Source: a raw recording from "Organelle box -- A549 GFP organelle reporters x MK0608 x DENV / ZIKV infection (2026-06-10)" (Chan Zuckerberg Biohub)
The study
Live A549 human lung adenocarcinoma cells carry one GFP organelle marker and one mCherry virus reporter. They are imaged with or without dengue or Zika virus, and with MK-0608, an inhibitor of viral genome replication, or its solvent DMSO.

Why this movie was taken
It is one of several fields of the uninfected, DMSO-treated control; matching movies cover Zika infection and MK-0608 (30 uM). Fields of one well may overlap and are not independent replicates. Top left: GFP-TOMM20, mitochondrial outer membrane. Top right: label-free phase, one plane. Bottom left: mCherry pAL17, a Zika translocation sensor; from general knowledge, not the record, such sensors sit in the endoplasmic reticulum and enter the nucleus once cut by viral protease. Bottom right: merge, GFP green, mCherry magenta. Spinning-disk confocal, 0.352 µm per pixel; four frames, at 0, 6, 12 and 18 h after the first. GFP is a maximum projection that may miss part of the cells' depth. Fluorescence is reduced in size and shown at gamma 0.7 with fixed contrast; bright parts can saturate. Bleaching, drift and focus are uncorrected, and cells may move, divide or detach unseen between frames.

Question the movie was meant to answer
Without virus or antiviral, how do the mitochondria, the sensor's distribution and the cells look over 18 h, as a baseline for the other conditions?

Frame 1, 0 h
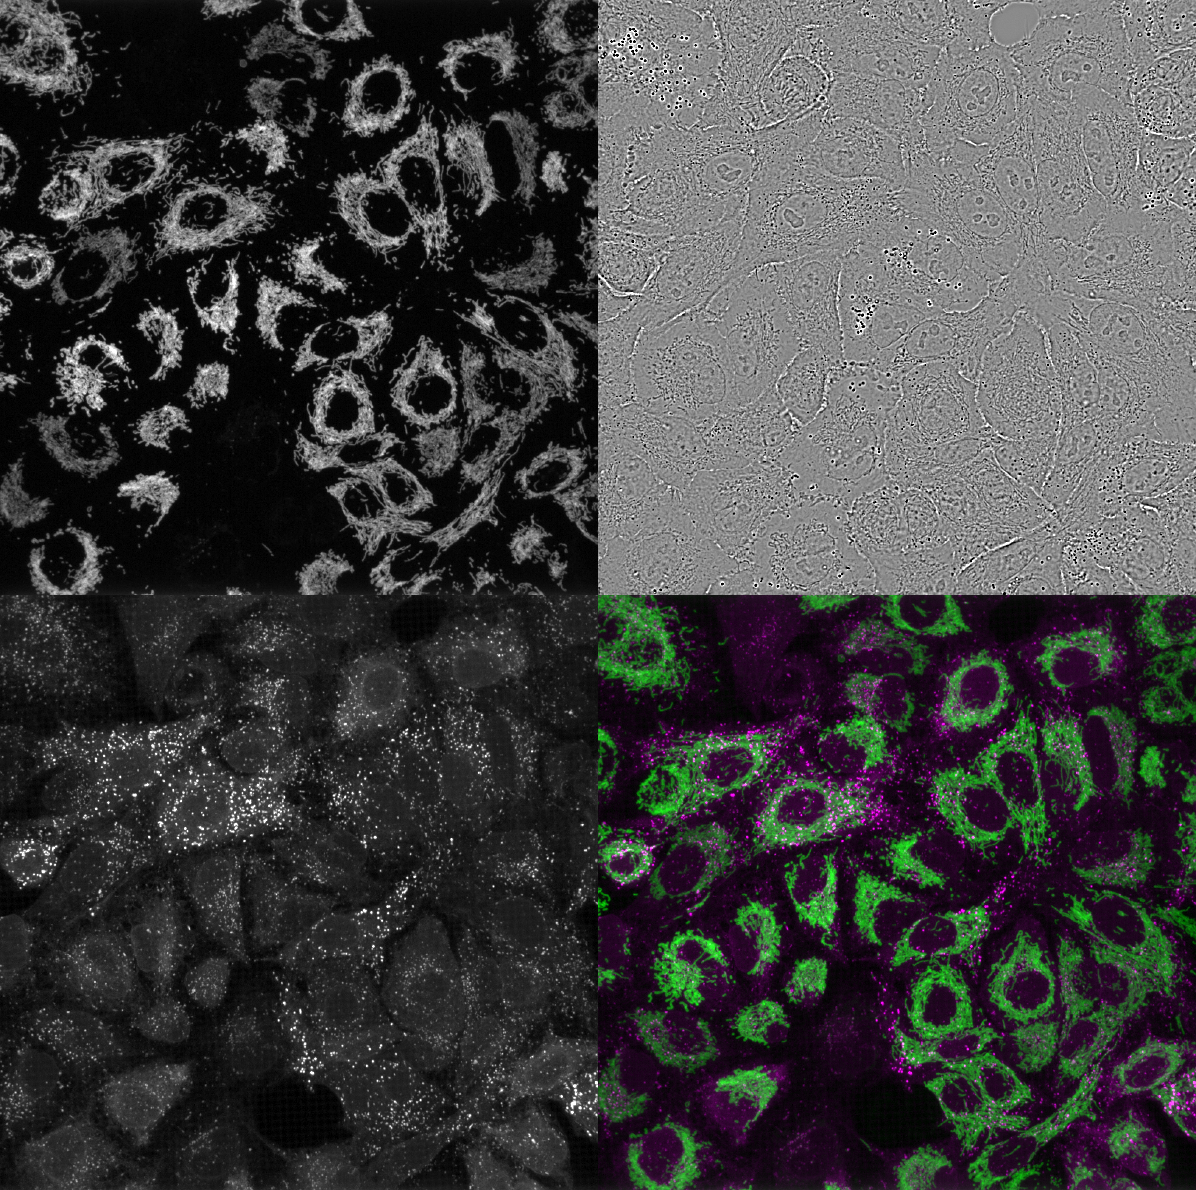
These A549 cells form a nearly confluent epithelial sheet, with one small cell-free gap at the upper edge. GFP-TOMM20, part of the import machinery on the outer mitochondrial membrane, outlines each cell's mitochondria, which supply ATP and normally keep remodelling by fusion, fission and transport along microtubules. The mCherry sensor is built to be held outside the nucleus, probably at the ER, until Zika protease cuts it and its reporter moves in. With no virus here, the movie tests how stable both readouts are during ordinary growth, crowding and 18 h of imaging.

At the start most cells look well spread and metabolically intact: phase shows smooth nuclei with distinct nucleoli, and most mitochondria are long tubules packed around the nucleus or gathered on one side, with shorter pieces toward the edges. One cell nearly lacking TOMM20 has pulled in its edges and thickened, perhaps before mitosis. TOMM20 brightness differs between cells and is almost absent in some, probably reflecting uneven reporter expression; a patch near the lower edge that looks empty in both reporters holds nuclei and cell borders in phase. The sensor is weak and diffuse, with bright cytoplasmic puncta that vary greatly from cell to cell. These may be lysosomes, where mCherry keeps its fluorescence [PMC3931630], or aggregates. Nuclei are mostly dimmer than their cytoplasm (typically about 0.8 of it) and a few match it, setting the background against which viral cleavage must be judged. Clusters of refractile granules in some cells could be lipid droplets or vesicles.

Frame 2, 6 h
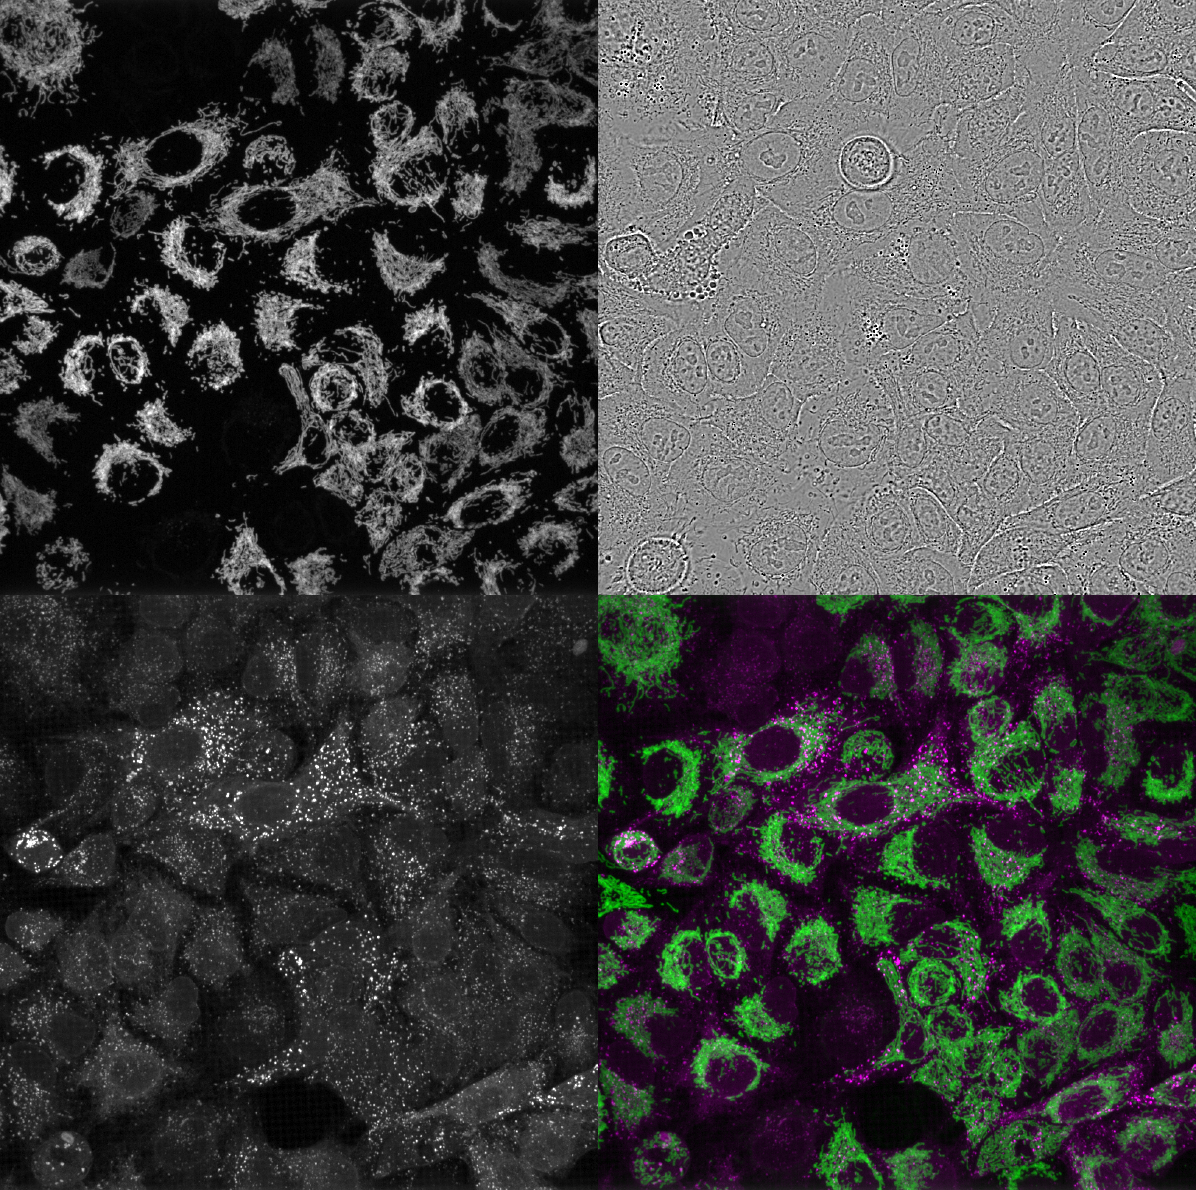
The sheet is proliferating and filling in, as expected for cycling A549 cells without virus. Two cells have rounded up with bright phase rims. Their mitochondria are short pieces, capped to one side in the upper cell and ringed around an empty centre in the lower, where the sensor is also excluded and condensed chromosomes could lie. This fits mitosis, when Cdk1-cyclin B activates Drp1-driven fission [PMC3542011], though chromosomes are not labelled and no division is caught. Several small, closely paired cells are probably recent daughters. The gap at the upper edge is now covered, and flat cells have replaced the retracted TOMM20-poor cell.

Most interphase cells keep tubular networks around or beside the nucleus, so there is no sheet-wide fragmentation or loss of TOMM20. Near the left edge, a single TOMM20-dim cell has been replaced by two small, equally dim cells joined by a neck, their margin beaded with blebs. They are probably daughters just after division, when blebbing is common, though stress could look similar. The compact, sensor-rich cell beside them still has a nucleus and a ring of tubular mitochondria.

The sensor remains patchy and punctate. Nuclei are mostly dimmer than their cytoplasm (about 0.75 of it), and a few match it without Zika protease. In rounded cells the sensor spreads through the cell body, so a lost nuclear boundary could mimic weak redistribution.

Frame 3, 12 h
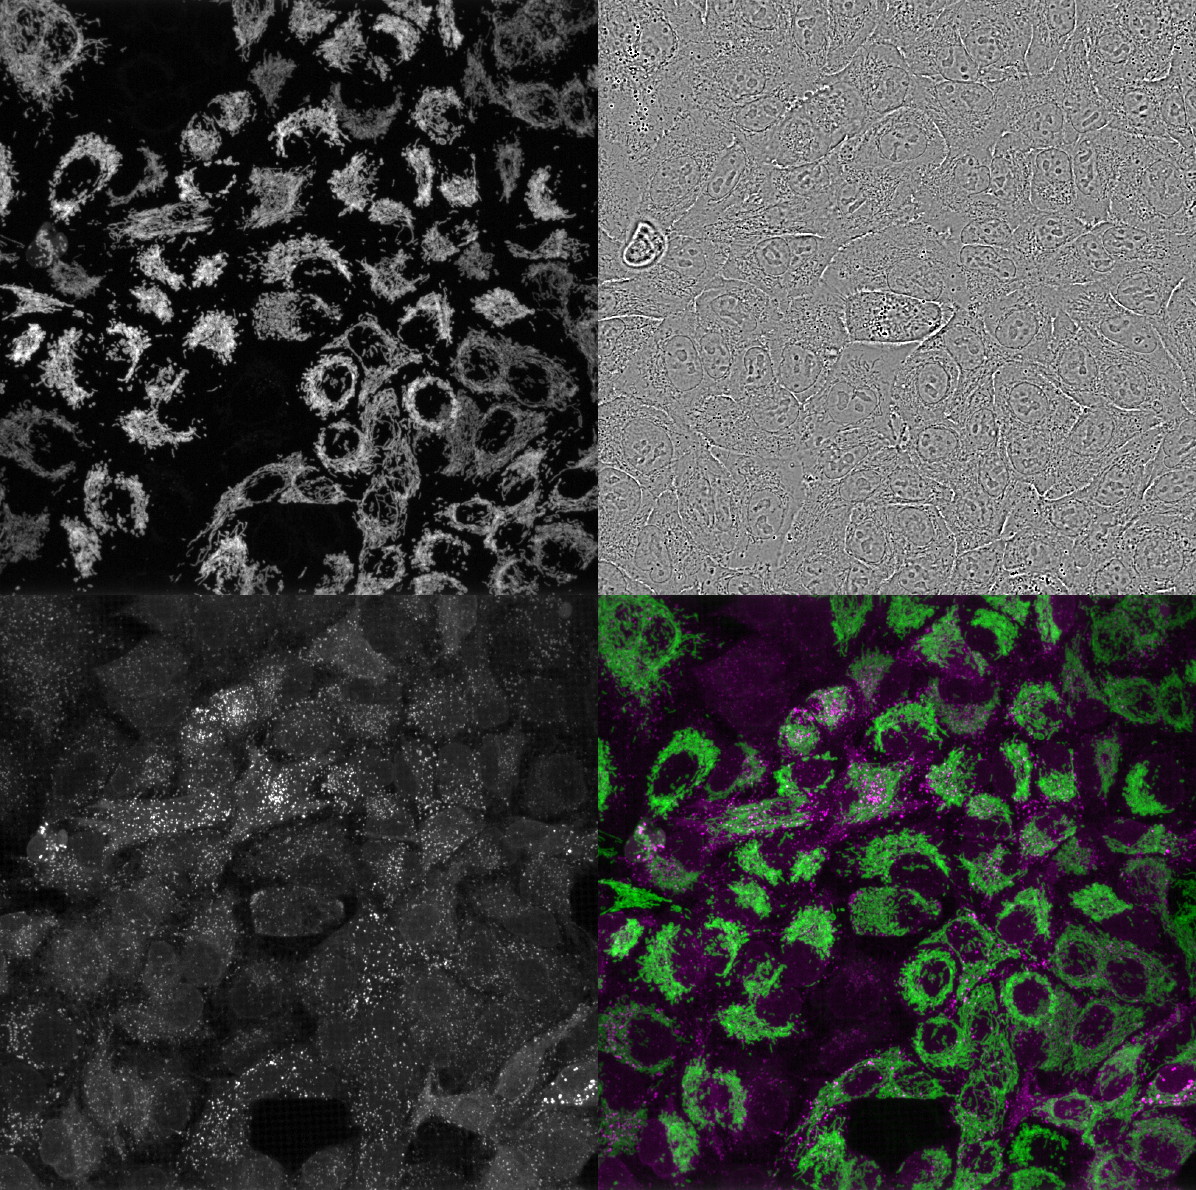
The sheet keeps proliferating: about 85 nuclei can be traced, against about 50 at 0 h, though the earlier phase image shows nuclei less clearly. The new cells are smaller, and many have compact, shorter and more granular mitochondria, while the lower-right cells keep long tubules. Across the field the change is slight: free tubule ends per unit length rise only about 10%. It probably reflects cells that have recently divided or are more crowded, rather than a general stress response, though a focus change could contribute.

Both rounded cells are gone from their places, consistent with completed mitosis and respreading. Two large sensor-rich cells have given way to about four smaller ones, including a compact pair, so both probably divided and shared out their puncta.

The compact, sensor-rich cell at the left edge has probably died: in its place is a shrunken, refractile remnant whose TOMM20 has become diffuse lobes with bright spots, still holding coarse sensor puncta. A TOMM20-dim cell beside it, probably from the blebbing pair, is spread and intact. A central cell with refractile granules has contracted into a dense, bright-edged polygon; its mitochondria are packed, short and granular, so it may be entering mitosis or retracting.

Bright sensor puncta cover about 45% less area than at 0 h, perhaps through division, turnover, focus or bleaching. Diffuse sensor has not fallen, and no nucleus is strongly enriched; one modestly exceeds its cytoplasm.

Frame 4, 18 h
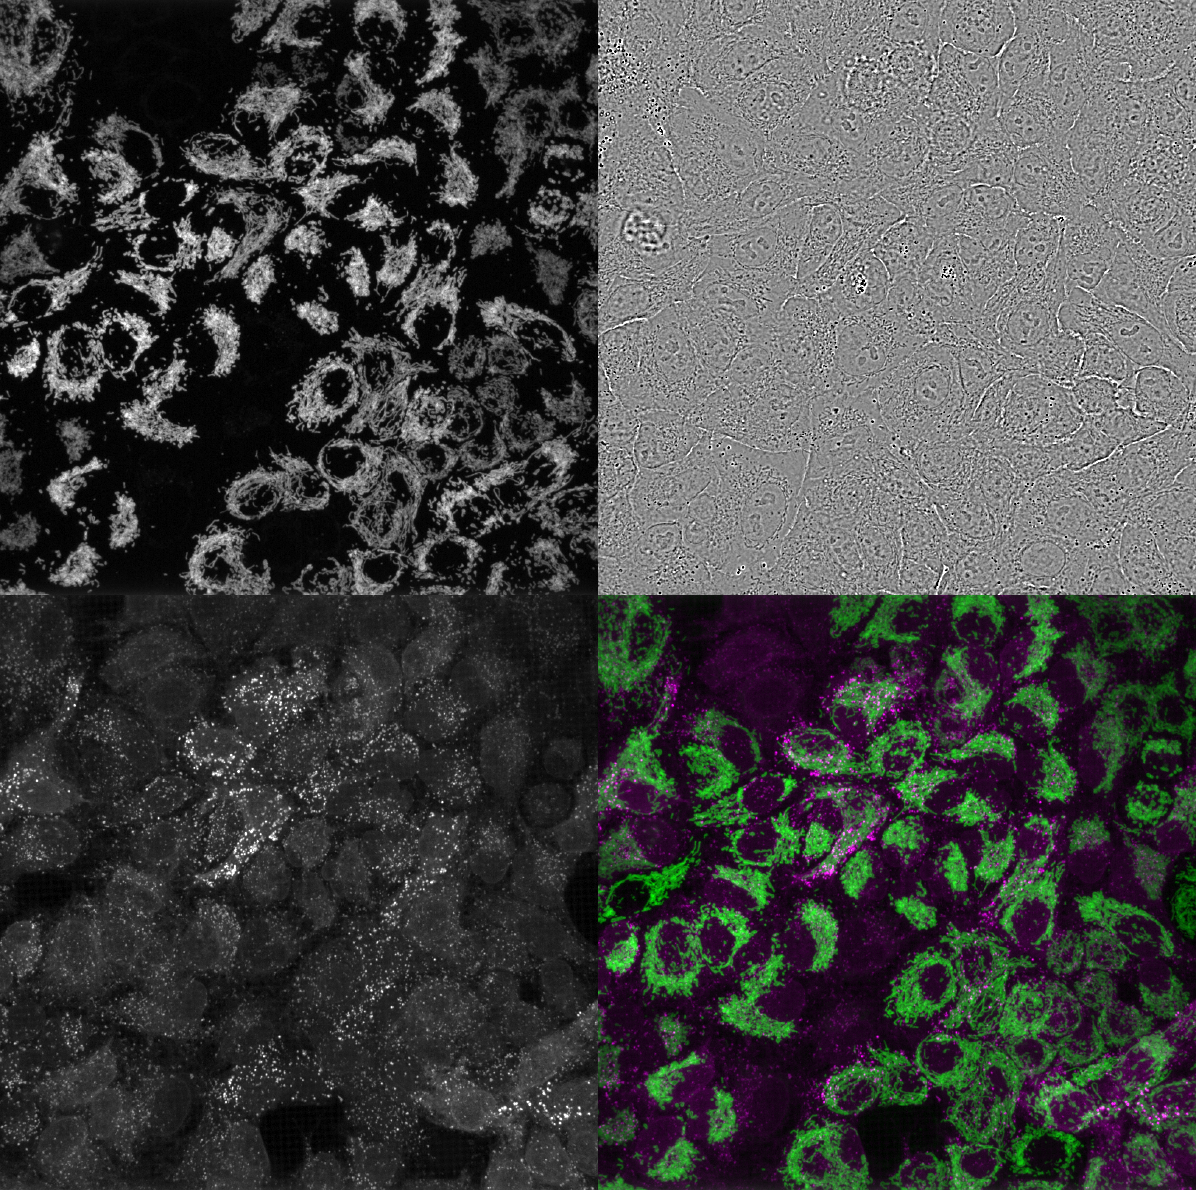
The uninfected sheet stays confluent and largely alive at 18 h, and its cells are still dividing and rearranging. Mitochondria remain mixed: sensor-rich cells where the compact pair lay at 12 h again show distinct tubules, fitting respreading after division, while many small cells stay granular. Free tubule ends across the field are about as frequent as at 12 h, so the slight shift has neither reversed nor grown into fragmentation.

Four small cells now occupy the places of the contracted central cell and its neighbour, each with roughly half the mitochondrial area those two cells had at 6 h, and refractile granules lie in two main clusters among them. Division of both is the likeliest explanation, though it happened unseen. The dying remnant at the left edge has become a cluster of vesicles with almost no TOMM20, fitting continued breakdown, or lifting out of the imaged depth. Near the top, coarse vesicles overlie two adjacent patches of dim, short mitochondria where a single TOMM20-dim cell lay, next to a sensor-rich cell with a normal network. This resembles the blebbing pair at 6 h, so recent division is plausible, but stress cannot be excluded.

Bright sensor puncta recover only partly and still cover about a third less area than at 0 h. Nuclei range from dimmer than their cytoplasm to about equal (typically 0.9). Some TOMM20-poor cells carry sensor, and a TOMM20-positive cell at the right edge lacks it, so expression varies partly independently; infection effects should be judged cell by cell.

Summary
Uninfected A549 cells grow as an epithelial sheet. Their mitochondria, outlined by TOMM20, normally remodel by fusion, fission and transport, while the sensor should stay outside the nucleus until Zika protease cuts it. At 0 h the sheet was nearly confluent, and most cells held tubular mitochondria around or beside the nucleus. By 6 h the one small gap had closed, two cells had rounded up, probably for mitosis, and a blebbing pair of small cells had replaced one cell. By 12 h the rounded cells were gone from their places and traceable nuclei had risen from about 50 to 85. By 18 h four small cells lay where a contracted cell and its neighbour had been, fitting division, though none was caught. A compact, sensor-rich cell at the left edge, still intact at 6 h, was a refractile remnant at 12 h and a vesicle cluster with almost no TOMM20 at 18 h, so it probably died. Mitochondria became slightly more granular by 12 h, mainly in small crowded cells, and stayed so at 18 h. Sensor puncta varied between cells and dimmed after 6 h, without sheet-wide nuclear accumulation.

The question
The movie answers partly. All four frames show a living, crowding sheet whose mitochondria range from tubular to granular, with no sheet-wide fragmentation or loss of TOMM20: free tubule ends rose about 13% over 18 h, against nearly 50% in a matching Zika field. The sensor stays weak, diffuse and punctate. Sampled nuclei were typically 0.75 to 0.9 of their cytoplasm, and the highest, at 12 h, was about 1.25, whereas translocated nuclei in that Zika field reached 3 to 8 times by 18 h. Faint nuclear signal alone therefore cannot indicate infection, but strong enrichment stands well clear of this baseline. Rounding, blebbing and apparent isolated death also belong to the baseline. One field at 6 h intervals cannot give rates of division or death, or fully separate remodelling from focus changes, and comparing single fields cannot establish the size of infection or MK-0608 effects.

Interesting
1. Coarse sensor puncta concentrate in a few cells and overlap mitochondria only slightly more than chance (about 57 to 63%, against 51 to 56% expected), so they do not trace mitochondria. They could be lysosomes holding persistent mCherry [PMC3931630], or aggregates. Confidence is moderate that they are not mitochondrial and low on identity. Test with LysoTracker or LAMP1, and with bafilomycin.

2. Many cells gather mitochondria on one side of the nucleus, and compact one-sided clusters seem commoner as the sheet crowds. This could reflect centrosome position, migration polarity, recent division or less room to spread. The asymmetry is clear, but its link to density is uncertain. Test by plating at several densities with centrosome labelling and microtubule disruption.

3. A large cell at the upper left corner keeps refractile granules and a broad mitochondrial network, with two nucleus-sized openings distinct at 12 and 18 h. It could be binucleate, polyploid, senescent or lipid-loaded, or two adjoining cells; confidence is low, from one example at the field edge. Test with DNA, membrane and neutral-lipid dyes and senescence-associated β-galactosidase, plus tracking for division.

